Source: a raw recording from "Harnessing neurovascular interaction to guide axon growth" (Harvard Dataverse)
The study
The authors grow microvessels from human brain endothelial cells (hCMEC/D3) and pericytes in collagen/hyaluronan gels, and study their barrier and their relation to growing axons. No neurons or axons are described in this assay.

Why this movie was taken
It is one of several stage positions in one device, inferred to be a May 2017 pilot of the barrier assay; fields may overlap, and not every field need contain a lumen. 4-kDa FITC-dextran is perfused through the gel, outside the vessels. Grey is 488 nm fluorescence: GFP pericytes and dextran share this channel; endothelial cells are unlabelled. Gel age is about day 6 by file dates; culture condition is unknown, and the file record mentions no thrombin. Single confocal plane, 1.24 µm/pixel, 204 frames, 0 to 132.8 min, 30 s steps (about 40 s from frame 128), several files joined across pauses: frames 67 (40.2 min) and 128 (78.8 min) each follow one. Pump rate by file name: unknown at first, 1 µL/min from frame 67, 3 µL/min from frame 128. Perfusion onset is unrecorded. Contrast is fixed, gamma 0.7. Frames are not registered, so drift can move cells or take them out of the plane. Abrupt view changes at frames 194 and 196 and scattered seams are artefacts.

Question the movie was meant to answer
How does dextran distribute in the gel over time, and does it enter cells or vessel lumens?

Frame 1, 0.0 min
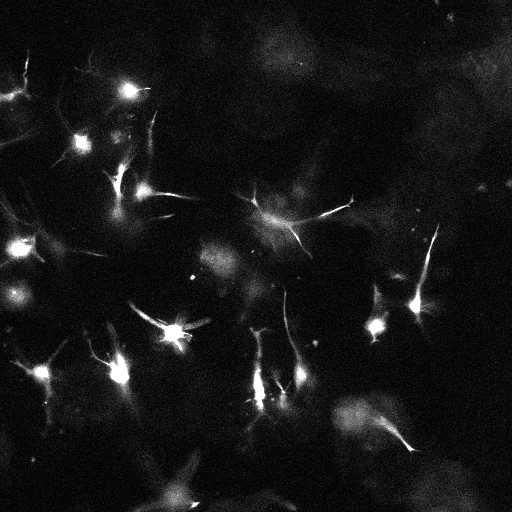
GFP pericytes have spread through the collagen/hyaluronan gel as separate, branching cells: compact, bright bodies send out one to several tapering processes, some forked at the tip, as expected of living mesenchymal cells gripping a fibrous matrix. Blurred bodies probably lie above or below the confocal plane. The endothelial cells are unlabelled, so any tubes they have built are invisible for now, and no pericytes line up along an obvious vessel; the processes point in many directions.

In brain capillaries, pericytes sit against the endothelium and help it form tight junctions that limit passage of small solutes. Here 4-kDa FITC-dextran, small enough to move readily through a hydrated gel by diffusion and flow, is delivered outside the vessels. If it fills the matrix, intact cells and sealed lumens should stand out as dark, excluded spaces, and a leaky lumen should fill in.

At this moment the matrix between cells is nearly black, so little dextran has reached this plane, or too little to detect. The bright cell bodies are therefore most simply read as GFP rather than tracer uptake, though the two share a channel. The dark gel cannot yet be taken as evidence of a barrier or a lumen.

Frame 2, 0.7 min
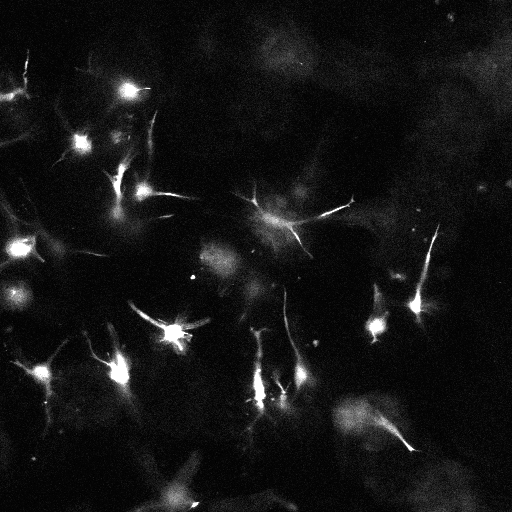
The system did not visibly change over these 30 seconds. The pericytes hold the same bodies, forks and process tips, including the long unbranched process and its forked neighbour, so no extension, retraction or migration can be resolved. That is expected: in other 3D collagen cultures, mesenchymal cells usually remodel their protrusions over minutes to hours, held by adhesions to the fibres. The cells also keep their positions to within about 0.2 µm, so the gel is not being measurably stretched or displaced by flow.

The matrix between cells stays nearly as dark as before, with no advancing front and no brightening. A 4-kDa dextran, which diffuses at about 150 µm²/s in water (PMC3821608), would spread at most about 90 µm through such a gel in this time, so a source outside the field might not have reached it yet, or perfusion may not have started. The steady cell signal still fits GFP, and barrier function remains untested here.

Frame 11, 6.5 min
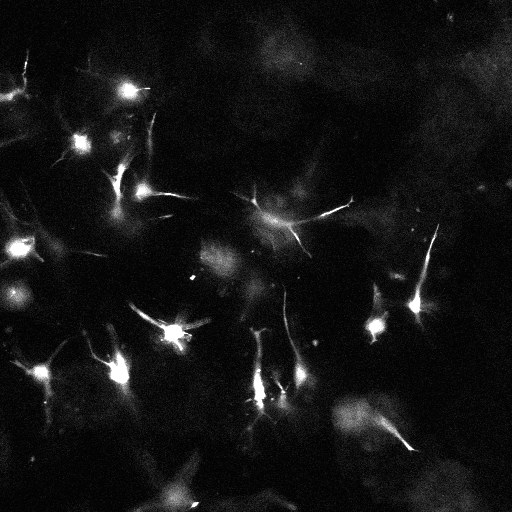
The pericytes keep their anchored shapes over these four and a half minutes: bodies, forks and long processes stay in place to within half a micrometre, so there is no migration and no measurable stretching of the gel. The fine fork at the basal end of the elongated cell beside the long unbranched process holds the same brightness throughout, so this thin protrusion is neither growing nor withdrawing.

The matrix still does not brighten. This interval would let 4-kDa dextran diffuse up to roughly 250 to 280 µm, so the steady signal makes delivery to this plane less likely so far, though a distant source or too dilute a tracer remains possible. Faint haze does border a darker area below the large branched pericyte. That could be out-of-focus cells or weak tracer excluded from a lumen, but because the contrast is not changing, it does not yet reveal a barrier.

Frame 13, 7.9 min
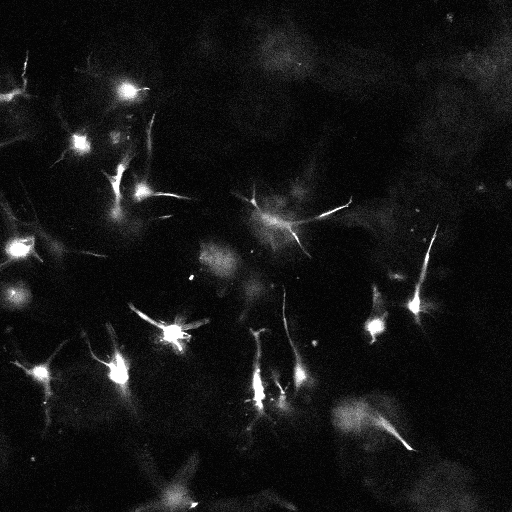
The pericytes stay anchored and the gel around them stays dark, so neither the cells nor the tracer visibly changed over these three to three and a half minutes, which include a pause in recording. All cell bodies and process tips shift together by less than a micrometre while keeping their spacing. That fits stage drift or slight movement of the whole gel better than migration, since crawling cells would move independently.

The fine basal fork on the elongated pericyte keeps its brightness, and the other thin processes hold their lengths. Stable tips across the pause suggest that the pericytes are gripping the matrix rather than actively probing it.

The matrix shows no dextran front, and the haze below the large branched pericyte keeps the same contrast. Out-of-focus pericytes therefore remain its simplest explanation, and lumen exclusion is still untested.

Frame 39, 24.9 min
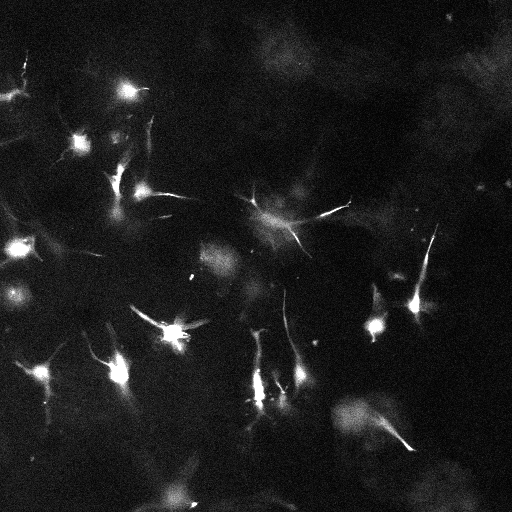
Dextran is now entering this part of the gel. The matrix between the pericytes begins to brighten at about 10 to 12 min on the crowded side, while the sparse side stays dark until about 14 to 16 min; the same small rise takes roughly seven minutes to pass from one side to the other. A gain or offset change should lift the whole field at once, so this delay favours tracer spreading from a source beyond the crowded side. Another position in the same device starts loading by about 8 min, which fits dye being delivered earlier nearer its source. The lack of a sharp front fits diffusion or slow interstitial flow. Glare from a filling channel nearby could add to it.

The pericytes keep their bodies and main processes, so the tracer's arrival provokes no visible contraction or migration. The stout multi-branched cell's long arm shortens by at most a few micrometres, and some fine branches fade, probably from small focus changes or bleaching. No cell body clearly gains signal, so uptake is not evident. No tube-shaped dark space has emerged either, but the tracer is still too faint to test a lumen's barrier.

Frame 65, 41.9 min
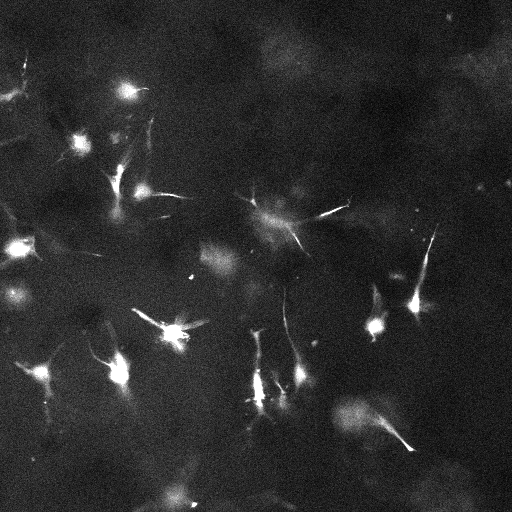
Dextran keeps filling the gel, and faster than at first. The matrix brightens steadily from 21.4 to 34.4 min, still more on the crowded side but now also on the sparse side, where the rate of rise nearly doubles, so the gradient supports the earlier idea of a source beyond the crowded side. The pump rate is not recorded for this period, so the quickening cannot be tied to a known flow.

The rising tracer now reveals what it does not enter: a small, soft-edged dark patch beside the process tips of the forked pericyte on the crowded side becomes clear by about 30 min and persists, with fainter ones near the upper pericytes. These are probably unlabelled endothelial cells, or pieces of tube, excluding dextran. Dense gel is possible too, and a single plane cannot show a sealed lumen.

The pericyte bodies stay anchored and show no clear uptake. Several fine tips fade or look slightly shorter, from bleaching, focus change, lost contrast or perhaps minor retraction; the stout multi-branched cell's long arm is already about 3 µm shorter than at the start.

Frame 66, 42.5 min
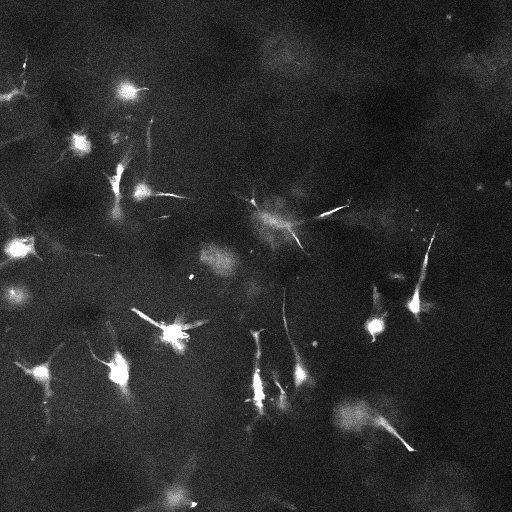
The system did not visibly change over these 30 seconds. The dextran in the matrix keeps nearly the same level and the same slope from the crowded side to the sparse side, because the slow loading under way adds less in this time than the flicker between images. The pump has not yet been set to its first recorded rate, so this pair says nothing about faster flow.

The dark patch beside the process tips of the forked pericyte persists in the same place, as expected of a real excluded volume rather than flicker. Its contrast is too weak and the interval too short to show whether dextran leaks in.

The pericytes stay anchored to within a tenth of a micrometre and their bodies gain no clear signal. Several fine processes dim slightly while others, such as a faint strand near the uppermost cells, become a little easier to see. Such small mixed changes are image noise or focus rather than retraction or growth.

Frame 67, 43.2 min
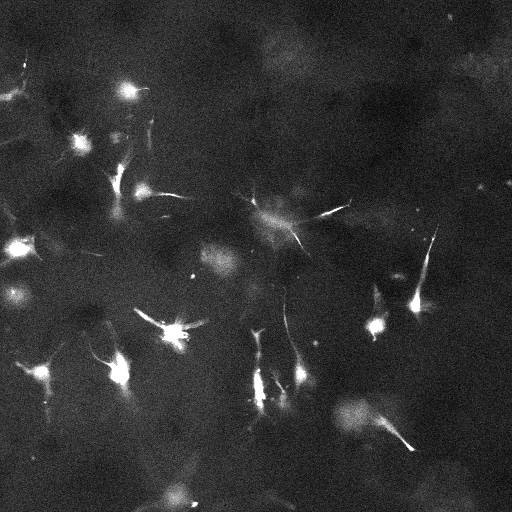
Dextran has kept accumulating through a pause of about five minutes, and the matrix is brighter across the field, from 34.9 to 40.2 min. This is the first view at 1 µL/min, but the gain is no larger than the earlier slow loading would give in the same time, so it is not a response to the pump. Because the faster supply may have only just begun, its effect cannot be judged yet.

Against this paler gel, the dark patch by the forked pericyte's process tips stays dark, and a broader, fainter one beside the blurred central cell is a little easier to see. Both fit volumes that tracer enters less readily, such as unlabelled endothelial cells, but neither has a wall or tube outline that would identify a lumen.

The pericytes shift together by less than a micrometre and keep their spacing, which indicates stage or whole-gel drift, not migration. The stout multi-branched cell's long arm is about 2 to 3 µm shorter after the pause, a hint of retraction; several fine strands change only in faintness, probably from a slight focus change. No cell body clearly takes up tracer.

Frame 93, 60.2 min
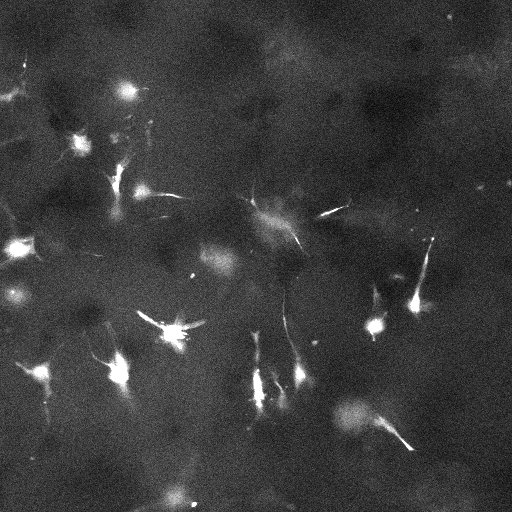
Dextran keeps accumulating in the matrix, and the unlabelled volumes it enters less readily now stand out better. The gel brightens gradually through these 13 minutes and remains brightest on the crowded side, with no front or jump. At 1 µL/min the gel loads no faster than it did before: the rate eases on the crowded side and stays the same on the sparse side, which now keeps pace. Slow transport through the gel, rather than the pump setting, probably still controls delivery to this plane.

The patch near the forked pericyte's process tips stays dark. Others sharpen beside the upper pericytes, below the large branched central pericyte and on the sparse side. Endothelial cells or tube segments could exclude tracer this way, and slower-filling gel could look similar. Some patches are irregular and nearly join, but none shows a wall or continuous tube, so lumen sealing remains untested.

The pericyte bodies stay anchored without clear uptake, but several processes withdraw. The stout multi-branched cell's long arm shortens by about 4 to 5 µm toward a stationary body, its opposite arm perhaps by 2 µm, and the needle-like process on the sparse side thins behind a small bright bead at its tip. Together these suggest slow retraction; bleaching or focus change could still contribute in the finest strands.

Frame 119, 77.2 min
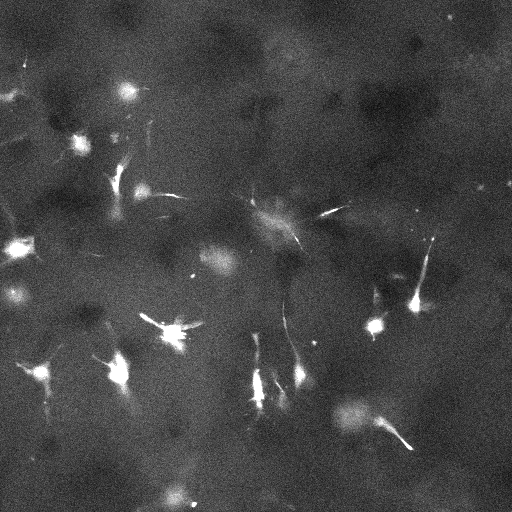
Dextran is still slowly accumulating in the matrix, at nearly equal rates on the crowded and sparse sides, with no front, while unlabelled volumes continue to exclude it. The patch by the forked pericyte's process tips has stayed dark since about 30 min, at roughly 40% of the signal of the gel around it, and those among the upper pericytes and at the far end of the long unbranched process stand out a little better. Free 4-kDa dextran should cross tens of micrometres of gel within a minute or so, so slower-filling gel, which I allowed earlier, now looks less likely. Endothelial cells or tube segments are probable, but no walled lumen is visible, and dense matrix that excludes tracer remains possible.

Slow retraction now looks more convincing in the stout multi-branched pericyte: its long arm keeps a bright, blunt tip as it shortens by about 4 µm in these 13 minutes, to 49 µm, toward a stationary body, while nearby specks hold position. Bleaching or drift explains that poorly, though tilt out of the plane could. Finer processes mostly dim. No pericyte clearly takes up tracer.

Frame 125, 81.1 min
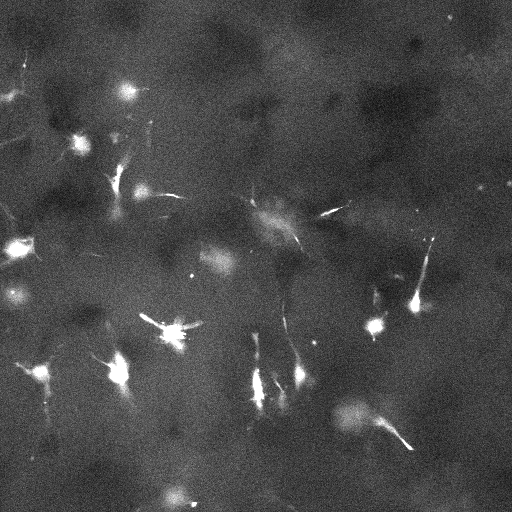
The system changes little over these three minutes, from 66.1 to 69.1 min. Dextran in the matrix rises only slightly, at the same slow rate as before and with the same slope from crowded to sparse side. The pump is still at 1 µL/min, so this is steady background loading rather than a response to a new flow. The pericytes keep their spacing, with no measurable strain of the gel.

The dark volumes hold their outlines and contrast, including the one by the forked pericyte's process tips. No tracer visibly enters them, although this interval is too short to test slow leak.

The stout multi-branched pericyte's long arm stays near 49 µm, so its retraction is either very slow or paused. Elsewhere, some fine strands dim while others, such as the thin process near the uppermost edge cell, become clearer, probably from a small focus shift. No pericyte clearly takes up tracer.

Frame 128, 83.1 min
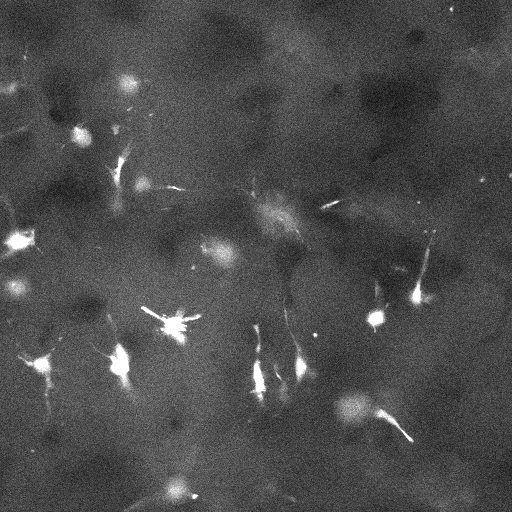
The whole gel shifts as one block relative to the imaging plane, while dextran in the matrix keeps its slow rise. Cells, specks and dark volumes all move the same way by about 10 µm in total and keep their spacing: about 7 µm comes in the first 30 seconds, still at 1 µL/min, and the rest across a pause of nearly nine minutes that ends with the pump at 3 µL/min. This is a rigid shift rather than migration or strain. Because most of it comes about nine minutes before the first view at 3 µL/min, stage or gel drift explains it better than pressure from that change.

The plane also changes slightly: a speck near the stout pericyte dims, while a thin process of the forked pericyte becomes clear. That process now seems to end at the edge of the persistent dark patch, where it could be touching unlabelled endothelium, but one plane cannot prove contact.

The dark volume below the large branched central pericyte shows a narrow stalk running toward the long unbranched process more clearly. It could be a tube segment cut lengthwise, but no wall is visible. The gel gained only what slow loading predicts over the pause, no tracer clearly enters the stalk, and the stout pericyte's arm does not retract further.

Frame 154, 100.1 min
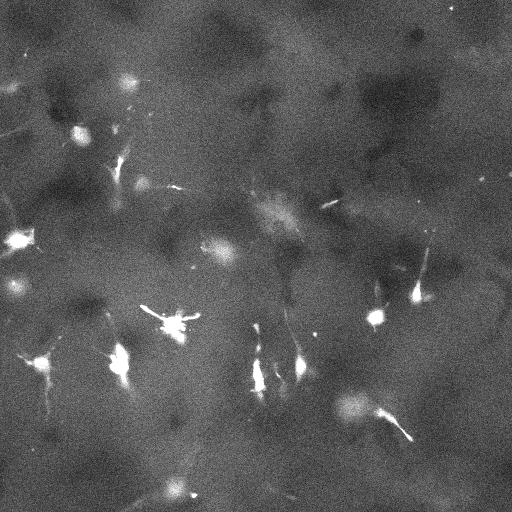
Dextran keeps loading the matrix while the unlabelled volumes still largely exclude it. Over these 18 minutes the gel brightens gradually, slightly faster in the middle and on the sparse side than on the crowded side, so the old gradient is levelling. There is no front. Eighteen minutes after the first view at 3 µL/min, the loading rate has not increased, so transport through the gel probably still limits delivery here.

Against the brighter gel, narrow dark bands become easier to see: a branching one below the broad dark patch on the upper sparse side, and a curved one at that side's edge. These elongated, connected shapes fit endothelial cords or tubes better than isolated cells. Their contrast does not fade, so rapid filling is not evident, but solid cords would look the same as sealed lumens.

The stout pericyte's long arm holds its length apart from a small drift shared by all cells, so its earlier shortening has not continued. The elongated pericyte's upper process has pinched into a chain of beads, which fits slow withdrawal, though a change of plane could contribute. No pericyte shows clear uptake, and other thin processes mostly dim, probably from focus change or bleaching.

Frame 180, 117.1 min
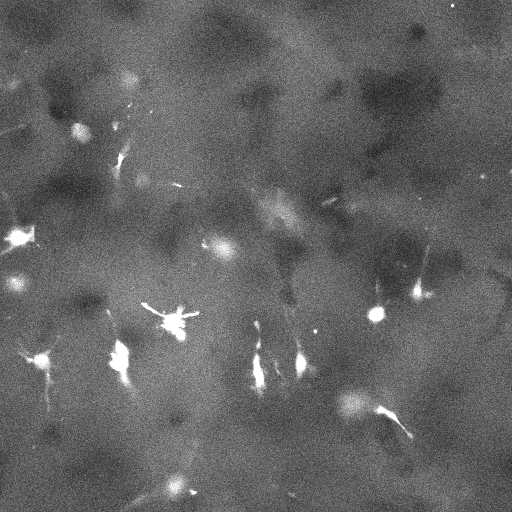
Dextran keeps loading the matrix without equalizing with the unlabelled volumes. Over these 19 minutes the gel brightens slowly and without a front, still with no surge about 37 minutes into 3 µL/min.

The volumes keep their contrast. The stalk below the large branched central pericyte now ends in a distinct dark knob near the tip of the long unbranched process, and the curved band at the sparse edge is sharper. A focus change contributes: the stout cell's middle branch and the forked pericyte's tip become clearer, while the needle-like process and a nearby speck fade.

In other work, hCMEC/D3 layers pass 4-kDa dextran at about 1.2 × 10⁻⁵ cm/s (PMC3623852), so a closed lumen about 20 µm wide should fill within a few minutes. About 85 minutes of exclusion by the patch at the forked pericyte's tips therefore fits solid endothelial cells or cords, an unusually tight lumen, or one flushed by tracer-free fluid.

The pericytes drift together by about 4 µm, with no clear uptake or renewed retraction.

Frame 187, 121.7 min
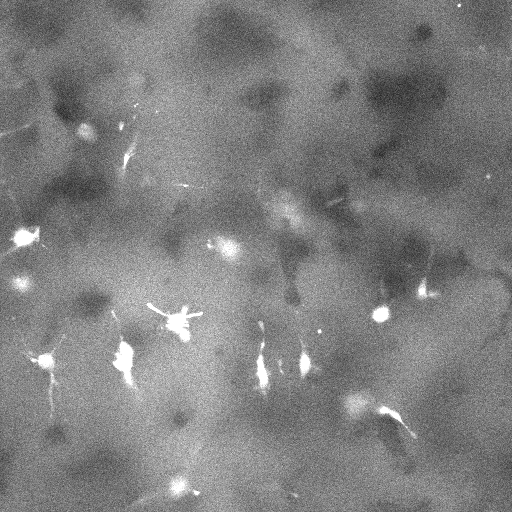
Dextran now loads the matrix far faster than at any earlier point. Until about 117.3 min the slow rise continues; then the gel brightens more than tenfold faster, first on the crowded side and last on the sparse side. Tracer-rich fluid is probably reaching this plane, nearly 40 minutes into 3 µL/min. The field also shifts as a block by about 6 µm, but a second position in the same device brightens sharply within the same minute, which a local move into a better-filled layer would not explain. Higher gain is also unlikely, because two blurred upper pericytes hold steady or dim slightly. What changed the supply is not recorded; the pump, the inlet or a blocked path could each be responsible.

The unlabelled volumes stay darker than the gel and brighten only in proportion to it: the stalk and its knob near the long unbranched process stand out, as does the curved band at the sparse edge. A dark band also becomes clearer beside the curved, slender pericyte. That pericyte could be lying along an endothelial cord, although contact is unproven and no walled lumen shows.

The pericytes keep their spacing and main arms, with no clear uptake or retraction.

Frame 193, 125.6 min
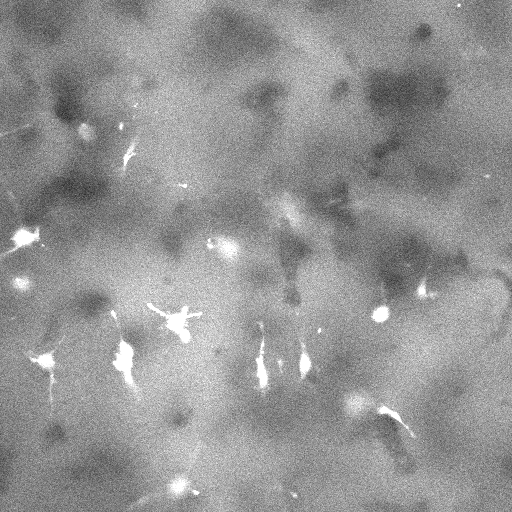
Dextran keeps loading the matrix quickly, and the sparse side is now catching up: it gains about three times as much, in relative terms, as the crowded side, whose rise is already ending. A broad diagonal swath between the curved, slender pericyte and the curved band at the sparse edge fills noticeably. The surge has crossed the field in about three minutes, at roughly 4 µm/s, faster than 4-kDa dextran would diffuse that far. The cells barely shift, so block movement does not explain it. Interstitial flow from the crowded side is more likely, although tracer arriving from another depth could look similar, and fading specks and fine tips show that focus still creeps.

The unlabelled volumes stay darker than the filling gel around them. Their interiors pale by the same fraction as the gel and at the same moment, within about a quarter of a minute. Slow leak would lag behind, so out-of-focus tracer, or very quick entry into only part of the volume, explains this better. The band beside the curved pericyte gains a clear, elongated outline, strengthening the case for an endothelial cord or tube there, but no wall or separate lumen is resolved.

The pericytes hold their bodies and main arms. Blurred, unsaturated bodies gain no more than the surrounding gel, so uptake is not evident, but the brightest bodies are too near saturation to reveal it.

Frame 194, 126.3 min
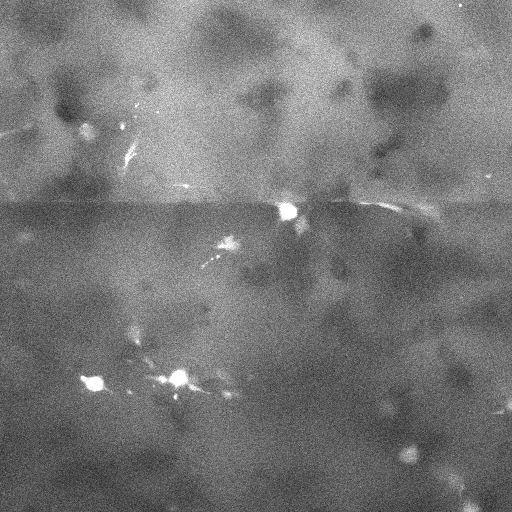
The living system shows no interpretable change in these 40 seconds: the view jumps partway through the scan, so the pericytes that seem to vanish, including the stout and forked ones, have not died or migrated. The strip scanned before the jump still holds the same upper pericytes and excluded volumes, shifted together by only a few micrometres, and its matrix dextran stays at about the same level.

Beyond the seam, different pericytes appear. A rounded, bright body now sits where a blurred one lay at mid-field, and the broad dark areas near it persist faintly, so this is probably another depth in roughly the same place, though a sideways move could contribute. One pericyte there has short opposing processes surrounded by separate bright pieces, and another a beaded strand. These could be branches crossing the plane or fragmented processes.

The gel there is dimmer, so dextran may be unevenly distributed with depth, but it has not washed out. No lumen wall is resolved in either part, and leak and uptake cannot be judged across the jump.

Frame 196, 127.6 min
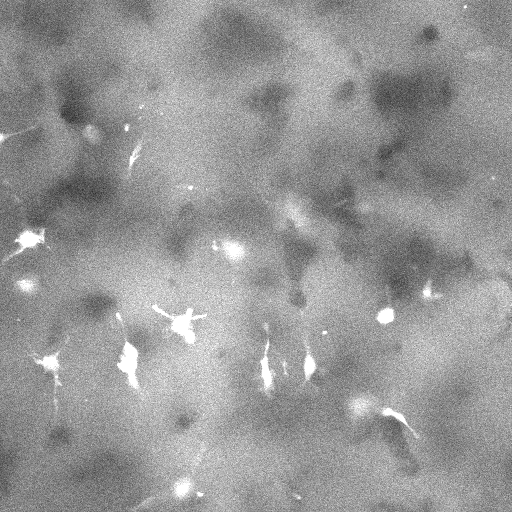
The same living pericytes are back in their places, confirming that the view left this plane and nothing happened to the cells: the stout, forked and long-processed cells return with the bodies and arms they had before the jump, shifted together by only about 6 µm.

The excursion was mainly in depth. At 126.4 min different pericytes are in focus, yet the broad excluded volumes near the uppermost cells keep their lateral positions to within about 5 µm. Those volumes therefore probably extend across several planes, more like thick endothelial aggregates or tube segments than thin single cells, although out-of-focus shadow could contribute. The pericyte with the beaded strand also resolves into a compact body with tapering processes, so branches crossing the plane now explain it better than the fragmentation I raised.

Back in the original plane, matrix dextran in the upper strip stays near its pre-jump level. The stalk with its knob, the patch by the forked pericyte's tips and the band beside the curved pericyte all remain dark. No rapid filling or uptake is evident, but no walled lumen is resolved, so sealing is still unproven.

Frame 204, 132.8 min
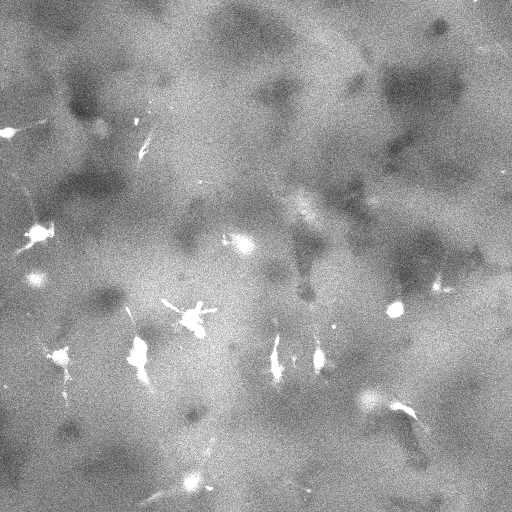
Dextran loading has essentially stopped in this plane. Over these five to six minutes the matrix stays level to within about 1 to 2% everywhere, after nearly doubling in places between 117 and 124 min. Supply may be in balance with spread into the surrounding gel, but another position in the same device is still filling, and focus still creeps here, so this is a local plateau rather than proof of equilibrium in the device.

The unlabelled volumes remain darker than the gel. The stalk and knob keep their contrast, and the band beside the curved pericyte holds its rounded end and sharp outline, so neither fills detectably. With the gel now steady, a leaky lumen should keep catching up, yet no volume does. This supports endothelial cords or tube segments, but without a resolved wall and separate interior, solid cords and sealed lumens still cannot be told apart.

The pericytes drift together by about 14 µm without changing their spacing, bringing more of the uppermost edge cell into view. The needle-like process fades while a fine strand above another edge pericyte clears, which fits refocusing better than remodelling. No uptake is evident: over two hours, dextran has mainly filled the matrix.

